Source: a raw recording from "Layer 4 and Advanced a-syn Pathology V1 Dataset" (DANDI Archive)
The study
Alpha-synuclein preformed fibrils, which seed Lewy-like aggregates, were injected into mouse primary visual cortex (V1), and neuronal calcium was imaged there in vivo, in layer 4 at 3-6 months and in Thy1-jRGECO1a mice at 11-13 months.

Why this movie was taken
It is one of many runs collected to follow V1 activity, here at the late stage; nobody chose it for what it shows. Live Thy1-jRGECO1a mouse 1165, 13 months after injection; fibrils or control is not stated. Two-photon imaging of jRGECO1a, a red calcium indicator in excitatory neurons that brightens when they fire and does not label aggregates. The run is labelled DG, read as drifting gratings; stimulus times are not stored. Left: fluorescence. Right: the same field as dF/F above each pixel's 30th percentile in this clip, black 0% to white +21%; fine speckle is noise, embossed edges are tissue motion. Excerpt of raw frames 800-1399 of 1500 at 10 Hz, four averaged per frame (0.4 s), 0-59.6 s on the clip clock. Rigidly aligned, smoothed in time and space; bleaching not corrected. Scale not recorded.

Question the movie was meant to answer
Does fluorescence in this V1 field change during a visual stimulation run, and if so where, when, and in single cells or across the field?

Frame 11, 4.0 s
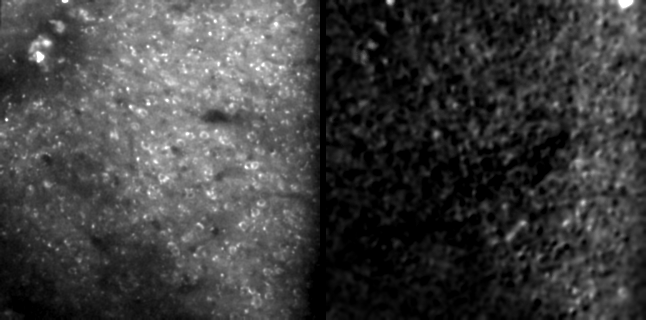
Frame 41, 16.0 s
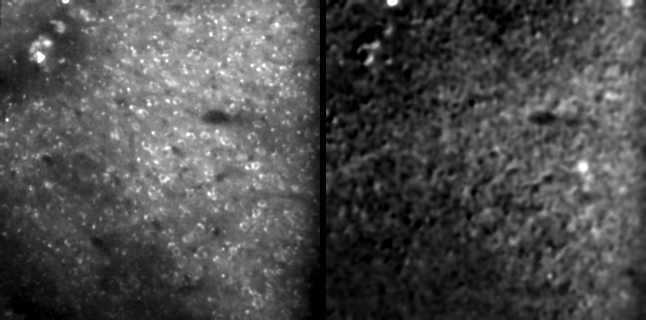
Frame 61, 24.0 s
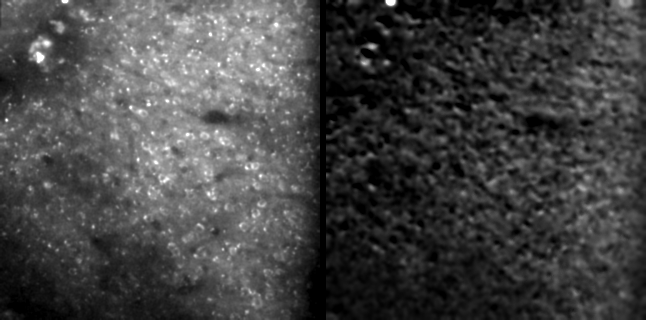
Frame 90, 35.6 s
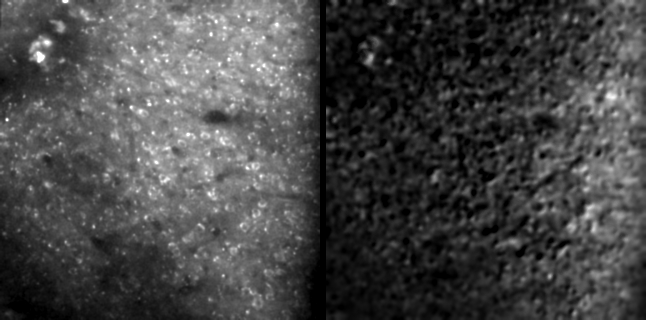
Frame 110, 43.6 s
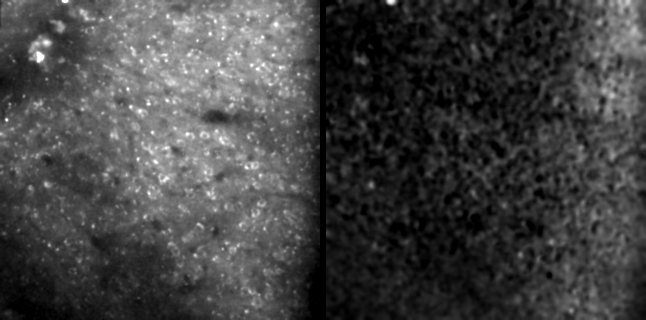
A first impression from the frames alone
Shared 4 s rhythm carried by haze between cells, with steady timing and variable amplitude. The kymograph shows vertical stripes about 4 s apart from about 3.6 to 55.6 s. They span the whole sampled strip, and somata change little. The timing holds while brightness differs several-fold, so an external clock with variable neuropil gain is likely. Gratings are a guess because stimulus times are absent. Stray display light or regular motion could add to it.

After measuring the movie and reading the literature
Visual cortex haze pulses with the stimulus clock
In all four visual stimulation runs examined, but neither of two runs without stimulation, the diffuse glow of mouse visual cortex brightens every 4.0 seconds; this is most likely an ordinary shared response to a repeating visual stimulus, though the stimulus times are missing and some screen light may be mixed in.

The fluorescence in this V1 field does pulse every 4 seconds, and mostly as haze. The cause was not tested directly: there is no stimulus log, laser-off run or behaviour record.

The period is 4.00 s, R2 0.79 against a null of 0.04. Fourteen of 14 lattice peaks from 3.6 to 55.6 s are present, with two extra peaks off the lattice. Size varies threefold, together across the field.

The first reader's picture needs two corrections. The border is not a separate source: in counts the rise grows from about 5 at left to 28 near x=290-299, then falls with the shading. And somata are not spared: bright spots rise 15.4 counts, their surround 14.1. What remains after subtracting the surround is small, with 5 or 12 of 364 spots locked, depending on the criterion.

All four DG runs, from three mice, carry the rhythm; neither spontaneous run does, although 517's waveform injected there is recovered at R2 0.40 and 0.47. Phase differs between DG runs. Excerpting, averaging and alignment were the same for all six, so they did not create it. An external stimulus clock is well supported; that it shows gratings comes from the label.

Is it tissue or display light? In this movie, 29 of 33 dark patches rise less than their surround, the largest vessel about half as much, and the rise scales with baseline at the shaded edge. Much of it is therefore laser-excited tissue. The evidence against is real. Dark patches still carry 0.83 of the surrounding rise at 0.71 of its baseline, and in 458 the ratio is 0.94, so a large share is unstructured: out-of-focus fluorescence, leak or both. In 516, 458 and 662, bright spots rise less than their surround. In 662 the pulse is a flat 3-4 counts over a tenfold brightness range, as leak would be. Motion and focus explain little in 517 but correlate up to 0.41 in 516 and 662. Small dF/F changes in these runs deserve a leak check.

The best reading, about 72%, is an ordinary visually driven neuropil signal. The nearest known result is PMC5519560: grating-locked neuropil in mouse V1, stronger and more reliable than cells and widely coherent. Only the indicator, age and study differ. Thy1-jRGECO1a work subtracts such haze (PMC6181368). The right-hand weighting, in three of four DG runs, may be retinotopy or rig geometry. Nothing can be said about alpha-synuclein, since injection status is unstated. The record reports none of this, and no source paper was found.

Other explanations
1. Display light: about 13% as main cause in 517; about 60% as a contributor somewhere in the DG runs. For: 662's rise is 2.5-4.1 counts over a tenfold baseline range, which meets the first reader's refutation criterion in that run; a sizeable unstructured share elsewhere. Against in 517: rise varies 5 to 28 counts across the field, falls in 29 of 33 dark patches and at the shaded edge, whereas leak adds equal counts. Light gated to line turnaround could weight one side but would not follow vessels or 516's dark rows. No out-of-tissue or laser-off pixels exist to settle it.
2. Arousal or movement timed by the stimulus: about 8%; not testable here.
3. Motion, focus or moving shading edge: about 4%. Folded residual shifts at most about 0.12 px, correlation with mean 0.981-0.985, |r| of signal with dx, dy, correlation and gain at most 0.20 in 517. But in 516 |r| reaches 0.39, and in 662 0.41, so motion or focus may contribute there.
4. Laser, scanner or averaging artefact: about 3%. Phase differs between runs; spontaneous runs, processed alike, lack it.
5. Fibril pathology: cannot be tested; injection status unstated.

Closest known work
Nearest: PMC5519560 (opened in passages). Two-photon OGB/GCaMP6s in mouse V1; moving gratings give neuropil dF/F generally stronger and far more reliable than neighbouring cells, with fluctuations coherent to at least 200 micrometres. Same: haze response locked to trials, above cells in dF/F, shared trial variation. Differs: green indicators, known stimulus (600 ms plus 1.5 s gray), no one-sided gradient in passages read. Left as new: only the case (jRGECO1a, aged fibril-study mouse, unlogged 4 s cycle).
PMC6181368 (opened in passages): Thy1-jRGECO1a V1 grating responses; neuropil subtracted with r=0.7; half-decay 110-180 ms by line. Same indicator and area; cells, not haze.
PMC8643497 (opened in passages): cortical dysfunction after striatal fibril seeding; neuropil corrected, no grating test in passages found.
PMC13175198 (opening only, not opened): visual evoked potentials in fibril mice.

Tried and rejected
Moving shading edge: -dF/dx profile does not match. Motion and focus in 517. Leak as the whole of 517: dark patches, edge scaling, fixed-column rows. Top-left bright cluster: 7.4 counts at baseline 798 against 3.3 at 228; not used because embossing shows there. Direction-sequence repeat: not tested, only 14-15 cycles. Averaging: ten 0.4 s frames fit 4 s exactly, so a slow fixed-cycle artefact was considered; rejected by differing phases and absence in spontaneous runs. The 2 s harmonic could be partly an aliased 2 Hz drift response; not separable without raw frames. Bleaching: cubic trend removed before folding. Off-lattice peaks map like the locked rise only moderately (r 0.57, 0.61). A check failed on an indexing error.

